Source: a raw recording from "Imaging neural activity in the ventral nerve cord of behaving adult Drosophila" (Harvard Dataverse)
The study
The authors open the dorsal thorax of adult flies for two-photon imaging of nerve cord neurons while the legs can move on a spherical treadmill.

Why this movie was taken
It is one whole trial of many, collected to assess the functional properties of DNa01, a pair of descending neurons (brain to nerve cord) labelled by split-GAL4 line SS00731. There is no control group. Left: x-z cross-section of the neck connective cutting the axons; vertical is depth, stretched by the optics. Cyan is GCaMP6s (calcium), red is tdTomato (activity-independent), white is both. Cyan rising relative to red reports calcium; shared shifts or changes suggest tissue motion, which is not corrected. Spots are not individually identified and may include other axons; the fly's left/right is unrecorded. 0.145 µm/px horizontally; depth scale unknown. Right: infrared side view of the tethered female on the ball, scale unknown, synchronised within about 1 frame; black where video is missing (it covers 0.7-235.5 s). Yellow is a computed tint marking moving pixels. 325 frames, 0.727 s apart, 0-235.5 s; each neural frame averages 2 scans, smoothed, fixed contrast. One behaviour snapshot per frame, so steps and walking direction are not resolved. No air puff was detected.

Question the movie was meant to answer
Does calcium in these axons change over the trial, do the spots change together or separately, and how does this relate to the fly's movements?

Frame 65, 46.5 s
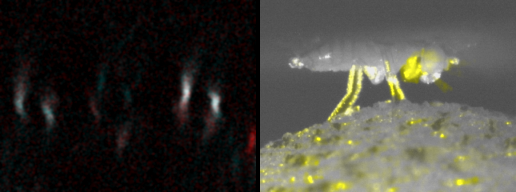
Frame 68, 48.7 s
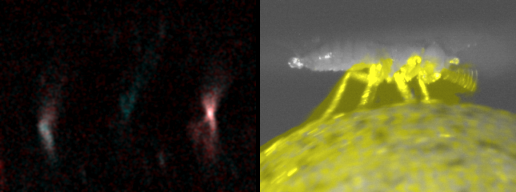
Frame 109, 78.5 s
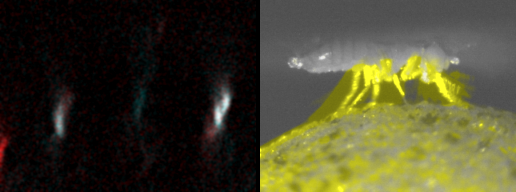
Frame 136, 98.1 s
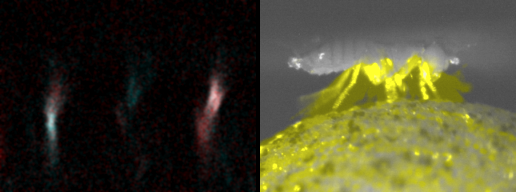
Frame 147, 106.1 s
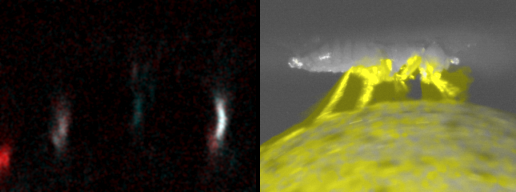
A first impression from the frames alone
Calcium recovery in a descending axon trails movement onset by about 2-3 s. Seen: the brighter axon's lowest ratio repeatedly falls at or just after movement restarts (48.7, 97.4, 162.8-163.5 and about 234.0 s). Recovery toward walking level takes about 2-3 s, and is only partial after 163.5 s. Established: GCaMP6s is slow, but a strong burst before or at walking onset would usually begin to show within several hundred milliseconds. Inference: this axon's firing may support or report ongoing walking, perhaps through feedback or steering once speed builds, rather than start it. Weak early firing hidden by the sensor, or changed axon segments, could give the same delay.

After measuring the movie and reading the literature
Neuron's slow calcium recovery mostly reflects sensor lag
After a tethered fly stops and walks again, calcium in one of its DNa01 nerve fibres takes about two seconds to recover, but firing that simply starts with movement and is blurred by the slow sensor predicts most of that time; some restarts show an extra one-sided delay of about a second whose cause was not tested.

Two tests that the first reader's idea needs could not be run: turn direction is not in these movies, and a 0.73 s frame with a slow sensor cannot show whether firing leads or follows the first step by a few hundred milliseconds.

DNa01 neurons carry commands from the fly's brain to leg circuits. The first reader saw calcium in the brighter axon reach its minimum as movement resumed, then recover over 2-3 s, and suggested the neuron supports or reports walking rather than starting it.

The dip is real. At 4 of 5 listed restarts the minimum lies at or one frame after the first moving frame (0.57 at 48.7 s, 0.44 at 97.4 s, 0.67 at 163.6 s, 0.15 at 233.4 s); full recovery, in about 2.2 s, is seen at 2. At 185 s the minimum comes before the stop. Three of 8 dips below 0.8 have no stop or slowing.

The step from delay to function fails. After a short stop the sensor is still decaying when walking resumes, so its minimum must fall there. Firing that follows movement, blurred by the half-decay the source paper uses, fits this axon with an extra delay of 0.2 s (-0.2 to 0.4). In 8 of 8 axon traces a 2-2.5 s firing delay fits worse than none, though 0.5 s fits about equally. Frame averaging and sensor blur could therefore produce most of the observation.

They do not produce all of it. At 97.4 s and after the final stop the right axon lies well below the model. In that last restart the left axon rises sooner: 0.22, 0.42, 0.69, 0.86 against 0.15, 0.17, 0.37, 0.61. Over 18 long-stop restarts in three flies, 13 of 36 axon onsets are at least 0.8 s late, which speaks against the sensor as a full account. The two axons differ by at least 0.8 s in 11 of 18, against about 2 expected from frame noise, but shuffled pairs differ as often (10.2), and 11 restarts come from one fly. The late side changes: right in 7, left in 10. Side-changing delays suggest steering, which is inference; a one-frame synchronisation error could add a shared shift.

The source paper already reports that these neurons follow walking, that left and right are moderately correlated, that each goes with turning to its side, and that its sensor cannot settle precedence. Electrode recordings show DNa01 dropping in brief stops and firing before steering; the onset average there is for DNa02. Little is left as new: possible one-sided restarts, to be tested by sorting restarts by recorded ball velocity.

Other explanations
1. True post-onset recruitment of DNa01 in ongoing walking or feedback, about 15%. For: 13 of 36 axon onsets 0.8 s or more late; f322-325 about 1 s late with the other axon rising sooner. Against: 23 of 36 not late; main right axon whole-trace delay 0.2 s; same fly's other trial has 0 of 3 right-axon onsets late; the late side changes.
2. Motion, focus or changed axon segment, about 5% as main cause. For: double images, shifts at restarts. Against: red is largely stable at the minima; gradual decay; present in 4 of 4 movies.
3. Synchronisation error of about 1 frame, about 5% as sole cause. It could produce a shared sub-second shift, including the 0.45 s median, but not two axons differing in the same frames.
4. Weak or early firing before movement hidden by sensor and frame rate: compatible with the main explanation and not excluded.

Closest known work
Nearest: PMC6197219 (opened): same neurons and data; walking and turning link reported and timing called unresolved. Left over here: restart-aligned recovery and the kernel check, which add no new biology.
PMC12279373 (opened, passages): whole-cell recordings; DNa01 and DNa02 depolarise just before ipsilateral steering and hyperpolarise when the fly briefly stops; firing leads behaviour by about 150 ms on average; DNa02 firing precedes movement onset by ~250 ms. That onset average is for DNa02, so DNa01 onset timing is not settled by it. Inhibiting DNa01 weakly lowers forward speed.
PMC12778575 (opened, passages): DNa01 calcium right-left difference tracks rotational velocity; many descending types are more active in walking. No restart latency in passages read.
PMC9605690 (opened, passages): descending population imaging with walking-onset averages and turn encoding; not DNa01 latency.

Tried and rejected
Ball-blur direction as a turning proxy: no relation to the left-right difference (|r| <= 0.11 for that difference); the proxy was not validated, so steering is untested. Plain cross-correlation puts the right axon 1.45 s after movement, but this shrinks to 0.2 s with the sensor kernel. Threshold latencies also show a split but depend on threshold. Choosing earlier and later axon after the fact inflates the split, so noise and shuffle nulls were added. The first event-fit script failed on one movie and was corrected. Could not be run: ball-velocity alignment, faster sensor, silencing. Searches for DNa01 restart timing found nothing closer.

